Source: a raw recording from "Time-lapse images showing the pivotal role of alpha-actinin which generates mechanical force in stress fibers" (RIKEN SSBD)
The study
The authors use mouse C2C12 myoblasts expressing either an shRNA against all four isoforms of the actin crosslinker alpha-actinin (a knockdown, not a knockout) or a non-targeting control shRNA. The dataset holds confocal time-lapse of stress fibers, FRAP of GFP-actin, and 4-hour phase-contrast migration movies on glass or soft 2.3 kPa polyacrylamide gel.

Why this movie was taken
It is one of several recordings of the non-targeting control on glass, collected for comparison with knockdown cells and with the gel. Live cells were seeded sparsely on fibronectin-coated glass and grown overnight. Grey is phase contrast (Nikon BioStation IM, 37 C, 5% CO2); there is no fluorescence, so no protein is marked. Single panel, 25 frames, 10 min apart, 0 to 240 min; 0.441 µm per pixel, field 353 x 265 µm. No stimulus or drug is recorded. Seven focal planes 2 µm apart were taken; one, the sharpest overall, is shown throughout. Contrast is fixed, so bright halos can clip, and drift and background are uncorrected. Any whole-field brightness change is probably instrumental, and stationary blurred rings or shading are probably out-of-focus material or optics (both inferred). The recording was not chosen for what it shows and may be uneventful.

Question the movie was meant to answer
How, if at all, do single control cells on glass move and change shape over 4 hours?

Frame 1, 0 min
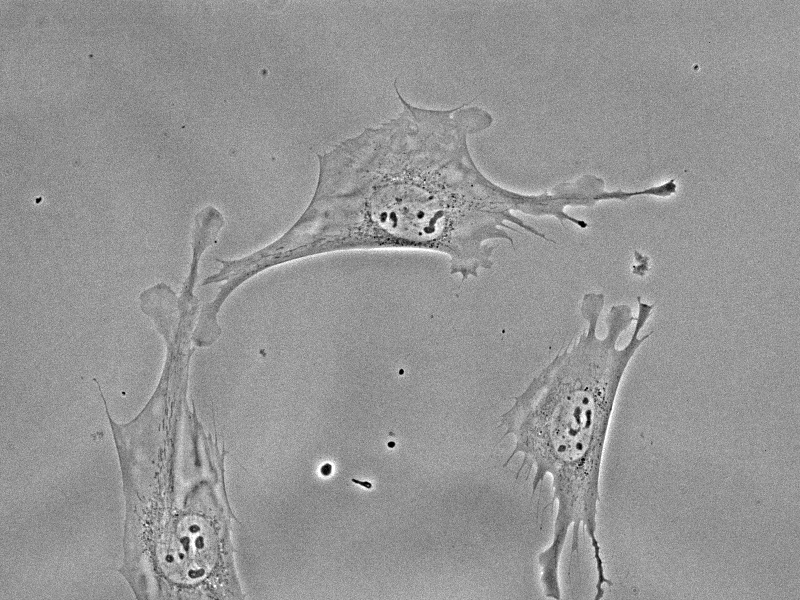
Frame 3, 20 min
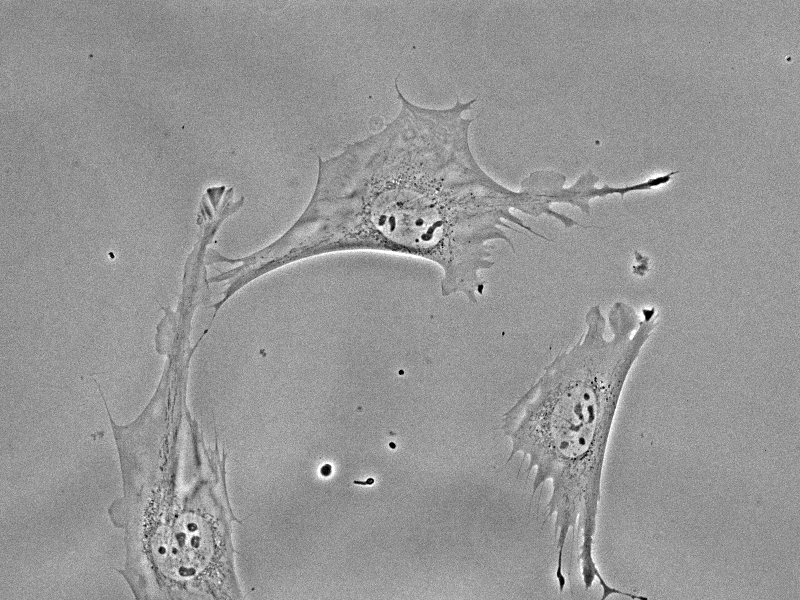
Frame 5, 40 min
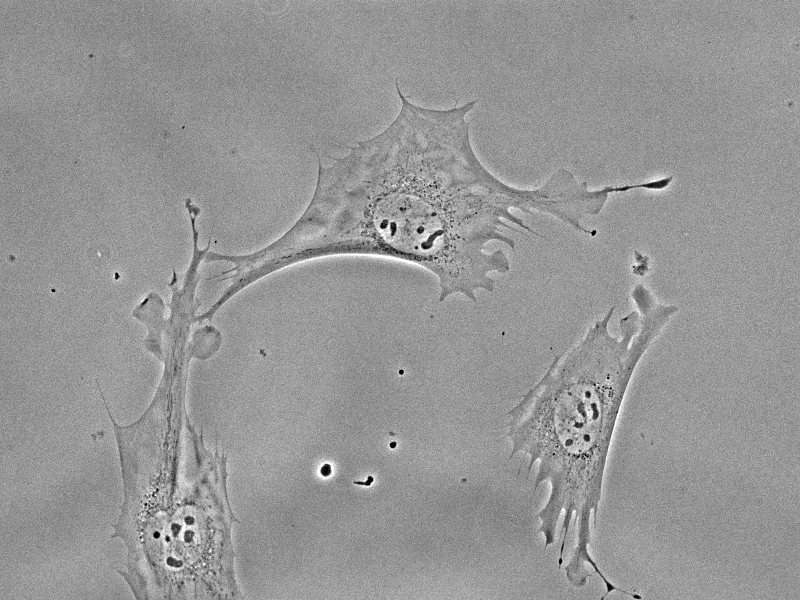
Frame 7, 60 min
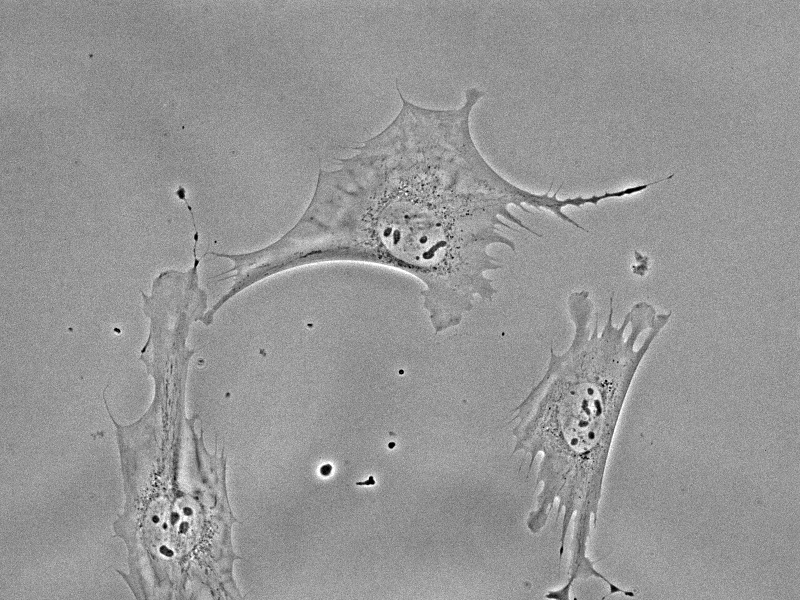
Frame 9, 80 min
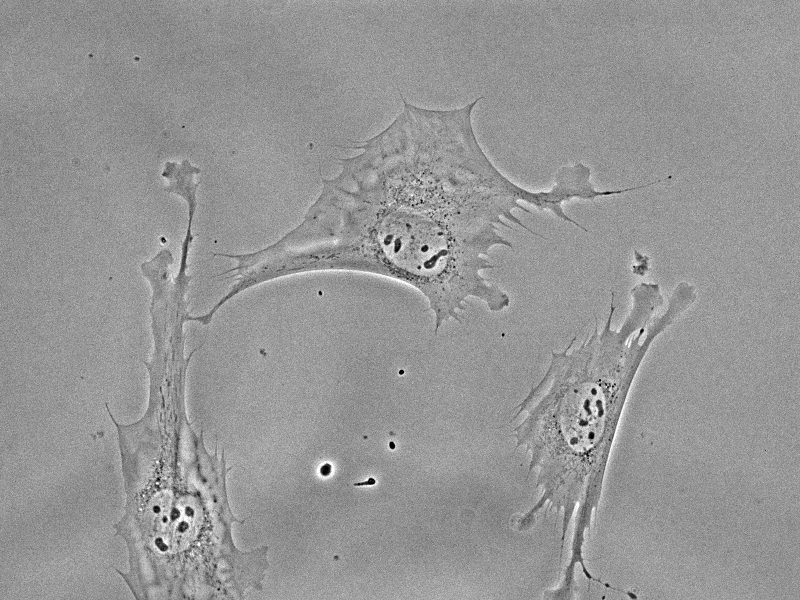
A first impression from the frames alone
Nucleus moves ahead while the organelle cloud stays behind. Seen: the nucleus creeps roughly 20 µm toward the lower lobes, and the dense granules that at first ringed it become a cap behind it, near where the nucleus started. The cap is clear from about 80 min and dense by 160-240 min. The notes treat the nucleus as a proxy for the body, but here it moves relative to the organelles. Known: in many migrating fibroblasts the nucleus sits behind the centrosome and Golgi. Inference: the nucleus is pulled or pushed forward independently, or the organelles are held by microtubules anchored toward the rear and the long process. This would be a reversed nucleus-organelle order in the one cell that looks most directional.

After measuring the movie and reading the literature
In one cell, granules lag the moving nucleus
In one mouse muscle precursor cell, the nucleus moved about 25 µm along with the shifting cell body while the small granules around it moved only about half as far in the first 140 minutes, leaving a cap of granules behind that was only partly closed by four hours.

The test that would settle the cause, labelled centrosome or organelles with perturbation, cannot be run on these films, and the source paper could not be opened. What follows concerns one cell.

In the upper cell the body shifts toward its lower lobes. Fixed debris moves no more than a pixel, so this is not drift. Three nucleoli travel down 25.7 µm in 180 min and then stop. The granules that ring the nucleus at first lag: within hand-drawn outlines they move 8-13 µm by 140 min while the nucleus moves 21 µm, at all three detection thresholds. By then 78% lie above the nuclear centre, against 68% of the nearby cytoplasm, so the cap is more than available space.

The first reader's further claim is only partly right. The cloud does not stay put: by 240 min it has moved 13-23 µm. Nor does the nucleus move far through the cell. The body centroid itself moves about 24 µm, and the nucleus lies 9, 14 and 10 µm below it at 0, 140 and 240 min. Recovery, however, is incomplete. The nucleus-granule offset shrinks by 2 µm for the strongest spots and 6 µm for the weakest threshold; strong spots remain capped (72% against 61% of area), and the automatic detector is noisy late. The number of detected spots also rises, so this is not one fixed set of granules followed through time.

Only one of seven focal planes is shown per time point, and which one is unknown. Nucleolar sharpness is steady and the granules are visible directly, so plane choice is unlikely to create the cap, but it could alter spot counts. Outlines were traced once by hand.

Repetition is poor. Of four cells whose order could be judged, this one shows the lag clearly; one control shows a weak version along one axis only; and two, the lower-left neighbour and a knockdown daughter, show the opposite order by eye. None of five other movies repeats it clearly.

My reading, inferred, is loose coupling: the nucleus keeps pace with the cell body and the organelles follow the cell centre more slowly. The nearest paper opened is on glioma cells, where the nucleus usually turns first and the centrosome lags and is often behind, even on uniform fibronectin. RPE1 cells realign their nucleus-Golgi axis over hours. What remains new is one unlabelled myoblast with a lag of order 140 min: an ordinary case of a known kind, not evidence of a reversed polarity axis.

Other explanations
1. Geometry: granules fill whatever cytoplasm is free. For: the gap above the nucleus grew from 32-34 to 41-44 µm; at threshold 9 the final distribution nearly matches area (0.65 vs 0.61). Against: at 140 min 0.78 vs 0.68, and strong spots still exceed area at 240 (0.72 vs 0.61). About 15% alone.
2. Nucleus moved independently while organelles are held toward the rear (the reader's inference). For: early lag; persistent cap of strong spots. Against: nucleus advances only about 5 µm relative to the body; all granule measures end 13-23 µm from their start, so they are not held. No force test possible. About 15%.
3. Plane choice, focus or thickness. One of seven planes is shown and its identity per frame is unknown. Nucleolar sharpness is steady (62-77, lowest in the last frame) and granules are visible directly, so it is unlikely to make a 10 µm shift, but it could change spot counts and thus the catch-up figure. About 5%.
4. The broad upper lamella is the true front, making the order textbook. Against: the body centroid moves down and the upper edge recedes. About 5%.
5. Stage drift: excluded.

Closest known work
PMC3972233 (Kiss 2014, opened): nearest. Live glioma nuclei and centrosomes: the nucleus usually turns first, centrosome lag 7-15 min, centrosome behind the nucleus 63-66% of the time on lines and 54-58% on homogeneous fibronectin, distances up to 40 µm in U87. It also cites wound-edge fibroblasts with a stationary centrosome and moving nucleus. Same: nucleus leads, partner follows through a flexible link. Differs: cell type, labelled centrosome rather than phase granules, shorter lag.
PMC8963884 (RPE1, opened): Nucleus-Golgi axis realigns hours after protrusion direction changes; cites Golgi behind the nucleus on 1D lines.
PMC9179490 (Dictyostelium, opened): centrosome behind the nucleus is usual there and in fast leukocytes.
PMC7593626 (myoblasts including C2C12, opened): normal centrosome toward the wound edge; the contrasting norm.
PMC10942803 (C2C12 on micropatterns, opened): organelle positions at fixed time points, not live lag.
PMC6373915 (mouse fibroblasts, opened): Golgi forward, nucleus rear.
Left as new: only one unlabelled C2C12 example with a lag of order 140 min.

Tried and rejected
First template coordinates missed their targets and were replaced. Debris at (401,371) was lost after about frame 19 when a lobe reached it, and was not used after that. A full catch-up of granules, as my first draft implied, is rejected: it depends on detection threshold (2-6 µm) and is noisy between frames. The early upward bias of the automatic detector is rejected as partly a filter effect (a check versus). Focus change as the cause was tested and judged unlikely. Not run or not possible: repeat hand tracings, single-granule tracking, other focal planes, organelle labels, perturbation. Literature searches for forward nuclear movement gave no nearer match.

